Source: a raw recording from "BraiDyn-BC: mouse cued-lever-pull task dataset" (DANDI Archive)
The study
25 water-restricted, head-fixed mice were trained over 15 sessions to pull a lever with the right forelimb within 1 s of a tone and hold it for a water drop, while the dorsal cortex was imaged. The collection links cortex-wide activity with movement and learning.

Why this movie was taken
It is one of many routine recordings, not chosen for its content; training day 4, awake female, 137 days old, VGluT1-Cre::Ai162. GCaMP6s in excitatory neurons reports population calcium, not single cells, through the intact skull. Left panel: blue-excited fluorescence, fixed contrast. Right panel: blue minus violet-excited dF/F (reduces blood-flow signals; some remain on vessels), against each pixel's 25th percentile in this clip, -3.8% black to +31.1% white; brighter = more active. Olfactory bulbs at top, visual cortex at bottom, left hemisphere on the left. Excerpt of 59.4 s, 199 frames, each averaging 9 raw frames (about 0.3 s), so faster events are blurred. Scale not recorded. Tones (0.2 s), each followed by a successful pull: 3.9, 13.8, 27.1, 55.6 s; water: 4.3, 14.2, 27.5, 56.0 s. The lever was also pulled at other times, and licks and body movement were logged.

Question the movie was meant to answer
How, if at all, does activity across the dorsal cortex vary with tones, pulls, licking and other movement?

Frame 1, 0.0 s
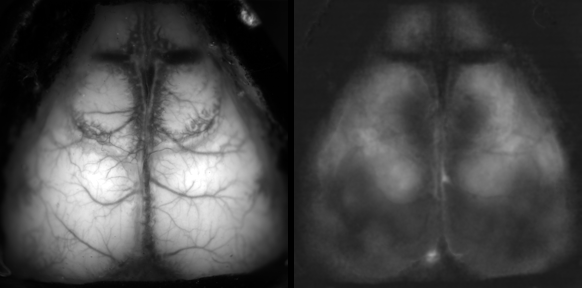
The dorsal cortex of this awake mouse is a sheet of interconnected areas: frontal motor cortex behind the olfactory bulbs, limb, trunk and face somatosensory cortex further back and to the side, retrosplenial cortex along the midline, and visual cortex at the rear. Its VGluT1 excitatory neurons carry GCaMP6s; spiking lets calcium in through voltage-gated channels, so each patch reports the summed activity of many cell bodies and their neurites, with a decay lasting around a second. Known wiring sends touch and limb feedback through thalamus to somatosensory cortex, which exchanges signals with motor cortex, while callosal axons couple the hemispheres. The task asks how a tone, a right-forelimb pull (mainly controlled by left motor cortex), water and licking recruit this network.

Almost 4 s before the first tone, the somatomotor network is already active as the mouse pulls the lever and touches the spout uncued. Both hemispheres show raised calcium (10–16%) in a rounded patch that probably covers hindlimb and neighbouring limb or trunk somatosensory cortex, and in a lateral frontal-to-face band, while medial frontal, retrosplenial and most visual cortex stay low. The pattern is near-symmetric although the pulling limb is the right one, so posture, face or tongue movement and their feedback probably contribute. The sharp bright spots on the midline follow vessels and are probably residual blood-flow signal.

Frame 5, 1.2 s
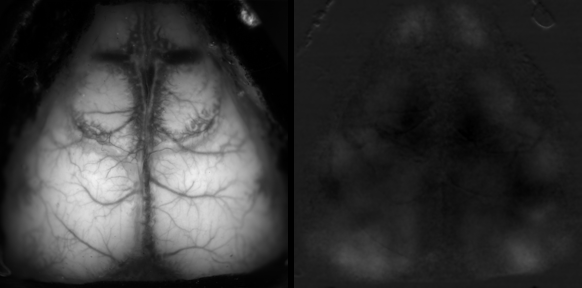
The somatomotor network switches off in both hemispheres, more than 2 s before the first tone. Calcium in the limb/trunk patches and the lateral frontal-to-face band holds for about 0.3 s, then falls, mostly between 0.6 and 0.9 s, to near baseline by 1.2 s. That speed fits GCaMP6s releasing calcium after firing drops, probably as a bout of movement or raised arousal ends. Medial frontal cortex, low from the start, dips below its baseline, so a cortex-wide decrease probably adds to the local decay; imperfect blood-flow correction could contribute.

Visual cortex follows a different course: its posterior parts brighten on both sides around 0.6 s, while somatomotor areas are already fading, and remain the most active cortex at 1.2 s despite dimming. This may be spontaneous visual activity or a state-related shift, but without eye or stimulus records the cause stays open. The fading of the midline vessel spots supports their vascular reading.

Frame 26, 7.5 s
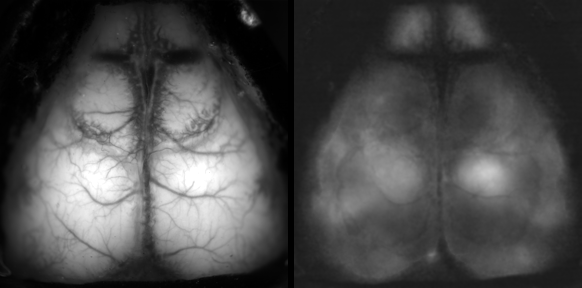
The cortex passes through a limb-silent state and then becomes strongly active with the first rewarded pull, in stages. Left visual cortex stays raised alone (7–8%) to 2.4 s. Lateral cortex, probably whisker and face areas with some frontal cortex, rises weakly on both sides from 2.7 to 3.3 s but is back to baseline by 3.6 s, so it does not run into the trial. Just before and around the tone the limb patches sink below baseline (to about −4% on the left) while medial frontal cortex rises slightly; no somatomotor build-up precedes the cue.

Frontal and lateral face cortex then leads, clearly active on both sides at 4.2 s with pull and first licks and peaking near 4.5–4.8 s. The limb patches follow about one frame behind, peak near 5.7 s and hold while the lever is held and licking continues, to 7.2 s; medial frontal cortex stays low. This order fits movement commands followed by body feedback, although tone, pull and licking are too close to separate.

By 7.5 s, as lever and spout are left, activity spreads across most cortex and the olfactory bulbs, perhaps with a change of posture, arousal or sniffing. The right limb patch now peaks above the left. Since the right forelimb's pathway is mainly crossed, this probably reflects left-limb or trunk movement. The midline vessel flare around the pull is probably movement-linked blood signal.

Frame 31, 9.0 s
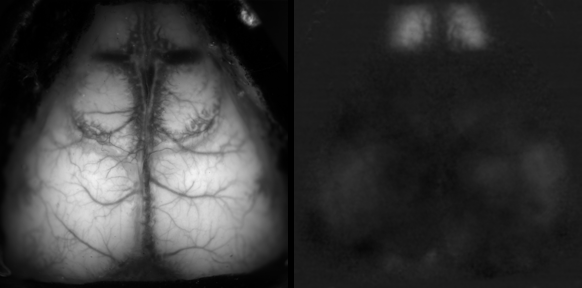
The cortex shuts down almost everywhere about 4 s after water, while the olfactory bulbs stay active. Calcium is still high at 7.8 s, falls fastest from 7.8 to 8.1 s, and by 9.0 s is near or slightly below baseline. Frontal motor cortex empties early; the right limb/trunk patch lingers to about 8.7 s, probably because it started highest, and faint lateral somatosensory activity remains. As at 0.6–1.2 s, the drop is near-synchronous across areas, which suggests that movement or arousal ended and excitatory drive fell broadly, leaving GCaMP6s to unbind calcium.

Posterior visual cortex again stands out, brightening slightly at 7.8 s and outlasting frontal areas before fading by 8.7 s. This repeat makes a state-linked visual response more plausible, but its cause stays unknown.

The bulbs, strong at 9.0 s, show that their activity is not simply tied to cortical arousal. Mitral and tufted cells there are probably still driven by sniffing or odour.

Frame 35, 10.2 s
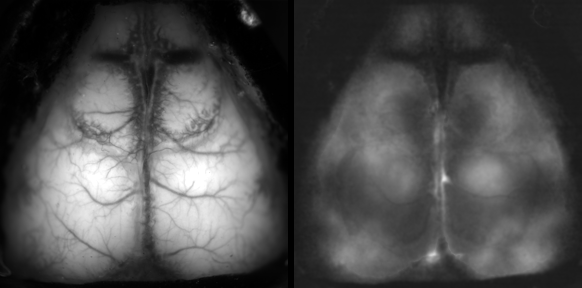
The cortex re-engages without a tone, over 3 s before the next one, as the mouse pulls the lever (9.7–10.4 s) and licks (9.4–10.4 s) uncued, so a cue is not needed to recruit this network. Lateral somatosensory cortex, probably whisker area, stays faintly active on both sides at 9.3 s, with a faint medial frontal rise, just before the first lick. Frontal, face and posterior visual cortex rise from 9.6 s, so visual activity can also accompany the start of a bout. Whisker cortex is then left relatively dim as pulling and licking take over.

Limb areas rise late. On the left, probable forelimb cortex leads (10% at 9.9 s), which fits the right-forelimb pull, while the hindlimb patch behind it, below baseline at 9.3 s, catches up only by 10.2 s. The right limb patch climbs from 9.6 s and again ends brighter, so feedback from other body parts probably adds to that of the pulling limb.

The olfactory bulbs fade while cortex rises, so the two do not climb together at bout onset. The midline vessel signal appears by 9.3 s, ahead of most cortical activity, so it probably reflects movement or a pressure change rather than activity-evoked flow.

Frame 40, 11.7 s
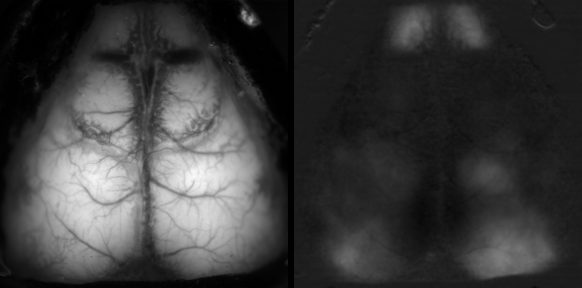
The uncued bout peaks and ends within about 2 s of its onset, leaving the cortex mostly quiet 2 s before the next tone. Frontal and lateral motor/face cortex peaks near 10.5 s and drops first. The limb patches hold to 10.8 s, then decline; the left nearly disappears while the right persists faintly at 11.7 s, consistent with stronger feedback from the left hindlimb or trunk. Medial retrosplenial cortex dips below baseline.

Posterior visual cortex peaks later, at about 10.8 s, and remains the most active cortex, more extensively on the right. For the third time it outlasts frontal areas as a bout ends, strengthening the state-linked reading, though eye movement or visual input could contribute.

The olfactory bulbs rise sharply from 10.8 to 11.1 s as cortex falls, then stay high. Their activity may follow a change in breathing or sniffing as movement stops. The midline vessel signal vanishes by 10.8 s, so a blood-flow contribution to the bulb rise cannot be excluded.

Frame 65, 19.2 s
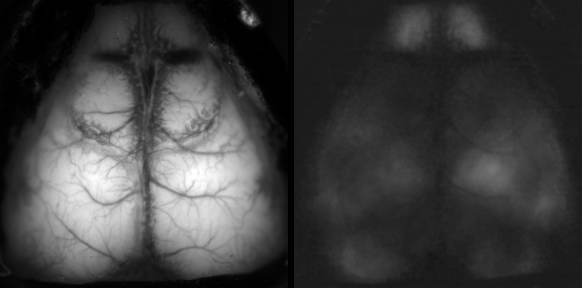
The second rewarded pull recruits the somatomotor network quickly and strongly, and limb cortex outlasts the pull. Before the tone, right limb cortex rises to about 7% at 12.9 s with a weak frontal and lateral rise, but this halves by 13.5 s, when visual cortex drops to about −4%; no pull is recorded, and nothing builds up into the cue. At 14.1 s activity is moderate (about 3–9%) and widespread, with a strong midline vessel flare; by 14.4–14.7 s frontal, lateral face and limb cortex reach 8–14% on both sides, as pulling and licking proceed and water arrives.

The limb patches stay high through a second pull (15.3–16.2 s) and peak near 16.8 s at about 16% on both sides, 0.6 s after the lever and spout were left. Frontal activity is already weakening. Drinking and holding therefore cannot explain the late peak alone; it probably includes bilateral hindlimb or trunk feedback from a posture change.

By 18.0 s, cortex has fallen below baseline in frontal and lateral areas, with visual cortex faint. Right limb cortex persists and rebounds to 11% at 18.9 s around a brief uncued pull at 18.6 s, more than the left. The right forelimb's pathway is mainly crossed, so this again points to other body movement. The bulbs are bright alongside cortex at 15.6 s, which argues against a simple opposition between them.

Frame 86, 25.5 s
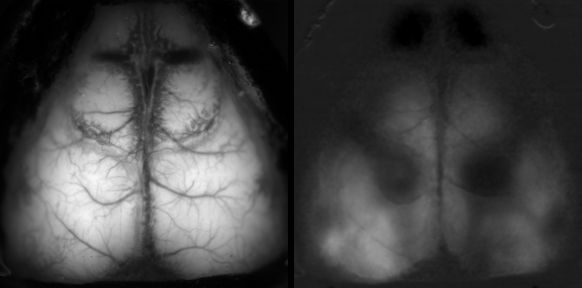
The cortex settles into a quiet period broken by weak uncued activity, then enters a pattern that nearly reverses the movement pattern, about 1.6 s before the third tone. Right limb cortex loses its residual activity by about 21.3 s after a small lateral and whisker rise at 20.7–21.0 s. Around an uncued pull at 22.1–22.5 s, forelimb, face and whisker cortex rise to 5–7% on both sides, while frontal motor cortex barely changes; another brief pull near 23.5 s brings only 3–4% in whisker and face areas. Short pulls without licking thus recruit far less cortex than the rewarded ones. By 24.6 s almost the whole cortex is at or below baseline.

Between 24.6 and 25.5 s, medial frontal, retrosplenial and posterolateral cortex (probably visual, parietal and posterior whisker areas) become active on both sides, most strongly in left posterior cortex. Limb cortex stays excluded as well-defined patches, darkest on the right. Medial frontal and retrosplenial areas were low during earlier bouts, so this is a different network state, not a weaker movement bout. Body movement is low around this time and no pull or lick is recorded, so the state may reflect stillness with little limb feedback.

The olfactory bulbs, fluctuating until now, fall far below baseline, perhaps from reduced sniffing or a breathing pause, though imperfect blood-flow correction could deepen the drop.

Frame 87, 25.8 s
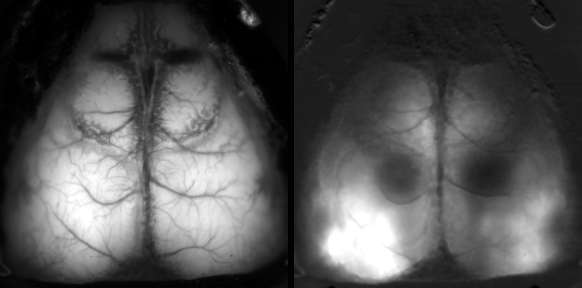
Excitatory neurons in posterior cortex fire in a strong, synchronous surge 1.3 s before the third tone, so neither the cue nor its rewarded pull can have caused it. Calcium across probable visual, parietal and posterior whisker cortex climbs steeply within one 0.3 s frame. It reaches the display ceiling over much of the left side and rises less evenly on the right, while medial frontal and retrosplenial cortex strengthen more modestly. The raw fluorescence brightens as well, so blood-flow correction did not create the event.

The limb patches stay dark on both sides although the cortex around them brightens, so this input is area-specific rather than a uniform rise in arousal. Recurrent and callosal connections probably help spread it, while visual or whisker input could add to it.

The olfactory bulbs return to near baseline, perhaps as breathing resumes. The embossed edges along skull and vessels come from a shift of a small fraction of a pixel, with no pull or lick recorded and body movement low, so they give no good evidence that the mouse starts to move, and they cannot explain such a broad, smooth rise.

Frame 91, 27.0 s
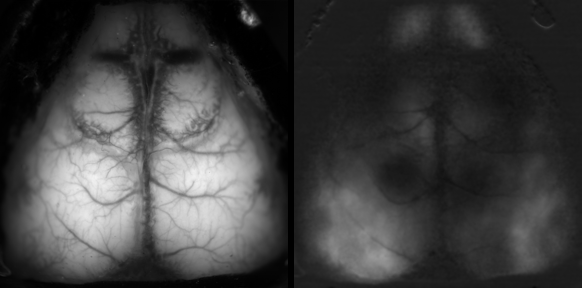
The posterior surge proves to be one synchronous burst of little more than a second that is still decaying as the third tone begins. Posterior cortex stays near the display ceiling on the left at 26.1 s while the right lateral strip strengthens. Both then fade smoothly from 26.4 to 27.0 s, as GCaMP6s would when it unbinds calcium after firing drops. Left posterolateral and visual cortex remains brightest at 27.0 s (about 10–15%), probably because it started highest; medial frontal and retrosplenial cortex are only a few per cent above baseline.

The limb patches fill partly at 26.1–26.4 s, the right from a darker start, but never exceed their surroundings and darken again, with the left now darker relative to its neighbours. Frontal cortex rises by only a few per cent and left face and forelimb cortex to about 9%, both fading with the burst, so this looks like weak spread rather than the somatomotor pattern, and a movement bout is unlikely.

The olfactory bulbs rebound at 26.1–26.4 s, behind the cortical peak, and remain raised as cortex fades, fitting resumed sniffing. Somatomotor cortex is back at baseline by 27.0 s, so it shows no preparatory activity before the tone.

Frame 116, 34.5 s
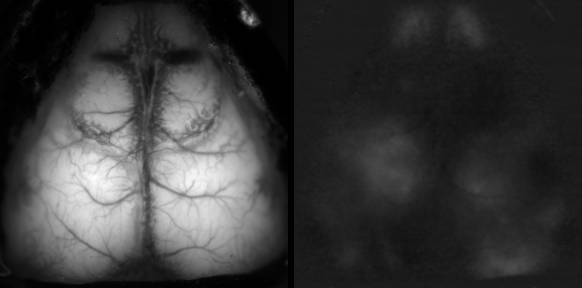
The third rewarded trial replaces the posterior burst with the familiar somatomotor pattern, so the pre-tone state does not prevent this network from engaging. Frontal, lateral and limb cortex are active on both sides by 27.6 s, within 0.5 s of pull onset, while medial frontal cortex stays low. Frontal activity then fades as the limb patches grow. Left limb cortex, including probable forelimb cortex, becomes the stronger side and peaks at about 16% at 30.0 s, at the end of a lever hold that lasts from 27.3 to 30.0 s, then falls within a second of release. This fits feedback from the holding right limb, with posture and drinking adding to it. Left whisker or parietal cortex is active at 30.0–30.3 s, and by 31.5 s most cortex is below baseline.

Visual cortex then surges from this low at 31.8 s, right more than left (about 18 and 9%, from near or below baseline one frame before), with retrosplenial cortex up and limb and lateral cortex still dark. It coincides with an uncued pull without licks (31.9–32.5 s), so it is a new event rather than the tail of the bout. Limb cortex fills next, again on the left (11% at 32.7 s). A further brief pull near 33.8 s brings another small left-limb rise that fades by 34.5 s.

The olfactory bulbs dim when midline vessels flare (27.9, 32.1 s) and brighten about a second later, so breathing, movement or residual blood signal may shape the bulb trace alongside neural activity.

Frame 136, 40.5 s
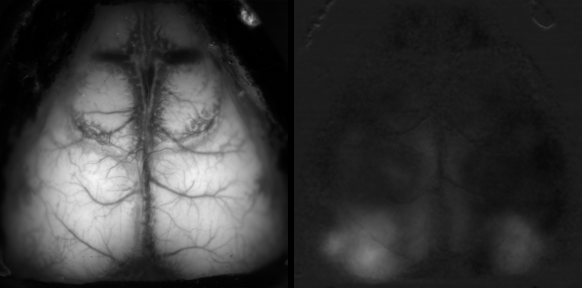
The cortex idles between trials with weak flickers around brief uncued pulls, then its visual areas activate on their own, about 15 s before the next tone. Left limb activity is gone by 35.4 s. The limb patches and a lateral, probably whisker and face, band return only weakly on both sides at about 36.0 s and again at 37.2–37.5 s (up to 6%), shortly after brief pulls at 35.7 and 36.9 s, and fade by 38.4 s.

Retrosplenial and visual cortex, below baseline at 36.6 s, then become the most active areas: retrosplenial cortex reaches 7–8% on both sides at 39.0–39.3 s, with limb cortex near baseline and the olfactory bulbs dark. This midline-posterior pattern resembles the 25.5 s state. At 39.6 s, after a brief pull at 39.4 s, it gives way to a weak rise across most cortex, and by 40.2 s nearly everything is back at baseline.

At 40.5 s visual cortex switches on afresh in focal patches on both sides, larger on the left (about 11%), with weak retrosplenial activity and dim limb cortex. With no bout, pull or lick just before it, visual activation is not merely a bout-ending response; spontaneous activity, eye movement or visual input could drive it.

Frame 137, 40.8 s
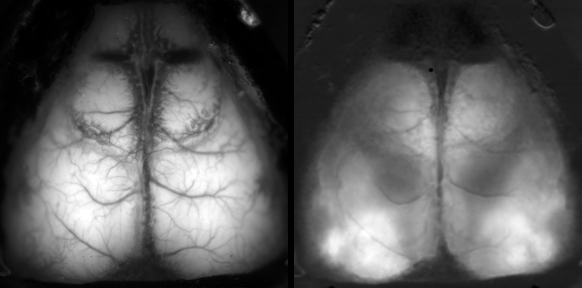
Excitatory neurons across nearly the whole dorsal cortex fire in a synchronous surge about 15 s before the next tone, so no cue can explain it. It is the largest one-frame rise in activity so far. The visual patches active at 40.5 s reach or approach the display ceiling on both sides within one 0.3 s frame, and medial frontal, retrosplenial and posterolateral cortex rise with them to about 17–27%. The raw fluorescence brightens too, so blood-flow correction did not create the event.

As at 25.8 s, the burst starts posteriorly and limb cortex responds least, but it is now more symmetric and recruits medial frontal cortex more strongly. The limb patches, together with forelimb, lateral face and frontal motor cortex on both sides, rise to only about 8–10%. The areas most active in movement bouts are thus the ones that take least part. Long-range corticocortical and callosal axons probably spread the activity, perhaps helped by an arousal or sensory input.

The olfactory bulbs stay low at this moment. No pull or lick is recorded since 39.4 s, and the skull shifts by only a small fraction of a pixel, so there is no good evidence that a startle or twitch triggered the burst.

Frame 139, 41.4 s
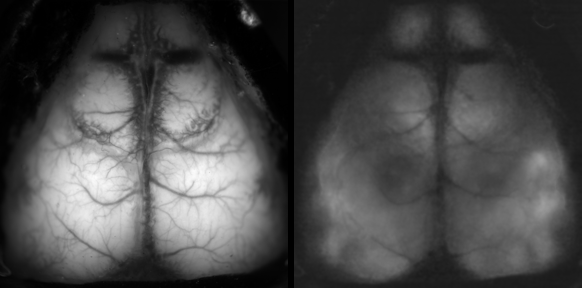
The synchronous surge subsides over about a second, as firing across the cortex probably drops. Visual patches already dim at 41.1 s while medial frontal and posterolateral cortex stay high; mean cortical calcium falls by about half between 40.8 and 41.4 s, leaving about 12% in medial frontal and posterior cortex, still as strong as a movement bout elsewhere. This course is compatible with GCaMP6s releasing calcium after a short burst. The fall is smooth and shared by areas far from vessels, so blood signal is unlikely to dominate it.

Right lateral cortex, probably whisker or neighbouring sensory areas, strengthens slightly at 41.1 s in its front part and declines more slowly than the visual patches, with a weaker band on the left. This lateral tail may reflect spread from neighbouring cortex or whisker movement. Limb patches stay dim throughout, so no limb-centred bout follows.

The olfactory bulbs rebound by 41.4 s, 0.6 s after the cortical peak. As at 26.1 s, bulb recovery follows a posterior burst, making this a recurring sequence, possibly tied to resumed sniffing or a delayed blood signal.

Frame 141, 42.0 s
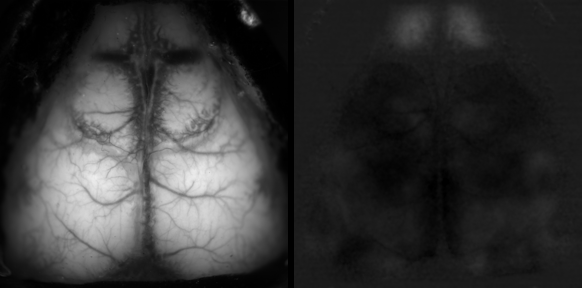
The cortex finishes the burst by dropping into a widespread low, so the surge gives way to reduced firing rather than a movement bout. Calcium falls steadily through 41.7 s, and by 42.0 s most areas lie somewhat below baseline. Retrosplenial cortex beside the midline and the left limb patch are lowest, followed by part of left visual cortex. Retrosplenial and visual cortex were strongly recruited in the burst, so they may enter a brief quiet phase, through synaptic inhibition, spike-driven potassium currents or loss of shared excitatory drive. The limb patch, however, was weakly recruited and falls just as low, so the dip does not simply follow how strongly an area fired; a shared loss of drive fits better. Delayed blood flow that is incompletely corrected could also deepen it, especially along the midline.

Right lateral, probably whisker, cortex fades more slowly and is only faintly raised at 42.0 s, so the lateral shift was a short tail and did not develop into sustained sensory activity.

The olfactory bulbs peak near 41.7 s, about 0.9 s behind the cortical surge, and are already dimming. They therefore follow the cortex with a delay rather than ignoring it, as continued sniffing after the event or a slow blood signal would produce.

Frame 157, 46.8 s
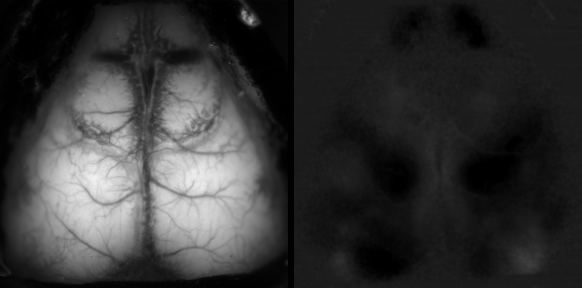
The somatomotor network runs one more brief uncued bout, over 11 s before the next tone, then drops into a low that is deepest in limb cortex. Faint frontal arcs appear at 42.6–42.9 s around a brief pull at 42.8 s, and a widespread dip follows at 43.5 s. Frontal, lateral and limb cortex are then active on both sides at 44.4 s and peak near 44.7 s, as the mouse pulls the lever (44.1–44.5 s) and licks, while medial frontal and much of posterior cortex stay low. With midline vessels flaring, this matches the rewarded bouts although no tone or water is given. By 45.3 s only weak limb signals remain, consistent with lingering body feedback.

Lateral and limb cortex falls well below baseline by 45.9 s. By 46.8 s medial frontal and retrosplenial cortex has recovered, but the limb patches and a band running laterally from them stay dark. Body movement is now minimal, so lost limb feedback, perhaps with local inhibition, could explain this. The pattern resembles the state before the 25.8 s burst, although visual cortex is now split: faintly active on the right, low on the left.

The bulbs are dark at 46.8 s without a vessel flare, so flares alone do not explain their dimming.

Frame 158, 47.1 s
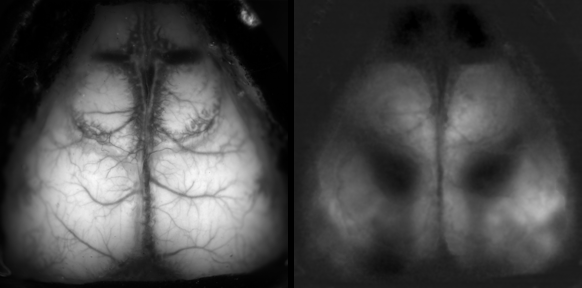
Excitatory neurons fire in a third rapid, widespread surge, about 8.5 s before the next tone, so it is again uncued. Within one 0.3 s frame, calcium rises across medial frontal, retrosplenial and posterolateral cortex on both sides, most strongly in right posterolateral cortex (probably parietal, posterior whisker or lateral visual areas). The raw fluorescence brightens too. The two earlier bursts favoured left or bilateral posterior cortex, so the strongest site varies, and here it lies in front of the right visual patch that was faintly active at 46.8 s.

The limb patches climb only from well below baseline to about baseline, and left visual cortex also stays dark. Areas already low thus take little part, perhaps because local inhibition or missing thalamic drive holds them down, while callosal and long-range axons recruit the rest.

The olfactory bulbs remain below baseline, as in the last burst. The skull edges show no clear displacement this time, so a twitch is less likely to be needed for onset.

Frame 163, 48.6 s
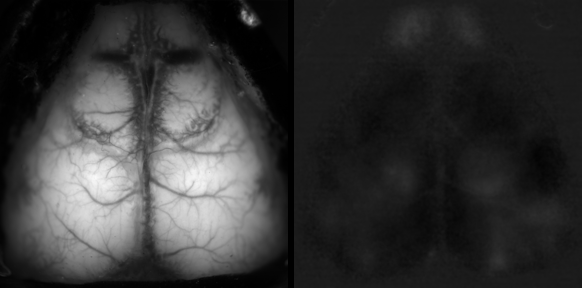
The burst winds down area by area, and limb cortex switches from excluded to relatively active around a brief uncued pull (47.5–47.8 s) that follows the burst's onset by 0.4 s. Medial frontal and retrosplenial cortex weaken at 47.4 s, hold to 47.7 s and then fade, and visual cortex drops to or below baseline on both sides at 47.4–47.7 s. Posterolateral cortex, strongest on the right, holds to 48.0 s.

The limb patches rise while their surroundings dim: they fill to about 4% by 47.7 s, join a band reaching posterolateral cortex at 48.0 s (6–7%), and are the most active cortex by 48.3 s, though only weakly. Rising calcium there cannot be slow sensor decay; its timing fits movement and feedback from the pull, with release from inhibition or spread from posterolateral cortex as alternatives. Frontal and lateral face cortex does not rise and overall body movement is low, so this is a small action rather than a full bout. It also raises the possibility that the burst belonged to a state preceding a self-started movement. By 48.6 s most cortex is near or below baseline, lowest in right lateral and retrosplenial cortex.

The olfactory bulbs recover by 48.0 s, the third such rebound after a burst, which strengthens a link with resumed breathing or sniffing, though breathing is not measured here.

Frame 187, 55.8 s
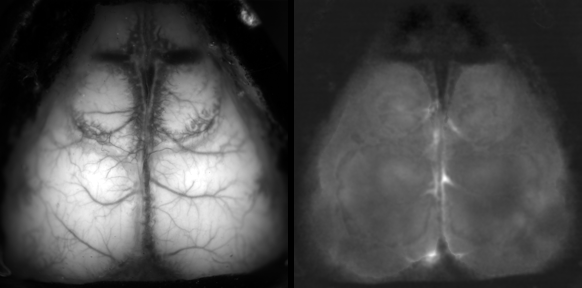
The fourth cue finds the cortex in a quiet state with little limb activity and is followed by an almost uniform activation. Weak signals alternate beforehand: right limb and visual patches at 49.8 s, then medial frontal and retrosplenial cortex with dark limb patches at 51.0 s, a faint widespread return including limb cortex (3–5%) at 51.9–52.2 s around a brief pull at 51.8 s, and limb exclusion again at 53.4–54.6 s. No surge occurs in this interval, so the limb-dark state does not reliably lead to one.

From 54.6 s frontal and medial cortex is faintly raised, and retrosplenial cortex climbs to 3–4% at 55.2 s, before the tone, and 7–8% in the frame that contains it. Midline cortex thus leads this trial, as expectation, arousal or a spontaneous event could arrange. At 55.8 s, with tone and pull just past and too early for drinking to explain much, calcium is raised by 6–11% across both hemispheres, including medial frontal and visual cortex, with only slight left limb emphasis. A broad first frame also opened the second rewarded pull, but more weakly and with less medial frontal activity, so a stronger global arousal or movement drive is likely here. Strong midline vessel flares and vessel-like contours mean blood signal or displacement may inflate the uniform part.

The olfactory bulbs stay low, as in the uncued bursts.

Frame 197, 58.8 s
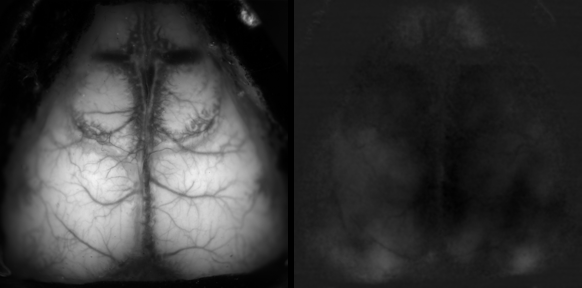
The near-uniform activation at the fourth cue resolves within 0.6 s into the somatomotor pattern, now with exceptionally strong visual cortex. By 56.4 s, 0.4 s after water, frontal, lateral and limb cortex is active on both sides while medial frontal cortex lags, so the breadth at 55.8 s was a brief onset phase. Frontal activity fades first. The limb patches hold near their peak (about 19% left, 15% right) while the lever is held, to 57.3 s, and decline over the next second after release. The left side is stronger and extends into probable forelimb cortex, as right-limb feedback from the pull and hold would predict; the large right-side response shows that other body movement contributes too.

Posterolateral visual cortex rises steeply at 56.1–56.4 s, peaks at 57.3–57.6 s (about 25% or more) and is still at 11–18% at 58.2 s, so here it joins early and also outlasts frontal cortex. Arousal, eye movement or visual input could drive it.

By 58.8 s most cortex is near or below baseline, lowest beside the posterior midline and in right posterolateral cortex, with small visual remnants. The olfactory bulbs rise by 57.3 s as the vessel flare subsides, then fade with cortex, so sniffing and residual blood signal remain hard to separate.

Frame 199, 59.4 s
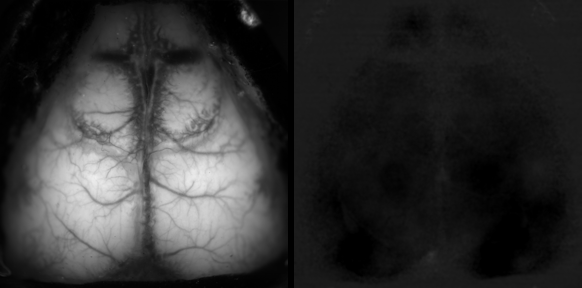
The cortex ends the clip in a widespread low about 3.4 s after water and 2 s after the lever was released, deepest in visual cortex and the right limb patch. Weak left somatosensory and posterior visual remnants mostly fade by 59.1 s. By 59.4 s, calcium in both visual areas lies near the bottom of the display range, more extensively on the right, while the posterior midline, lowest at 58.8 s, has partly recovered. Visual and limb cortex were the most strongly recruited areas in the bout and now fall furthest, which suggests a quiet phase from inhibition, spike-driven potassium currents or lost visual, arousal or limb drive. A delayed, incompletely corrected blood-flow response could deepen it.

The limb patches re-emerge as dark islands, larger on the right, consistent with lost limb feedback once movement stops. This partly resembles the state before some surges, but retrosplenial and visual cortex are not rising.

The olfactory bulbs drop from above to below baseline, lowest on the left, perhaps as sniffing pauses, since no vessel flare accompanies the fall.

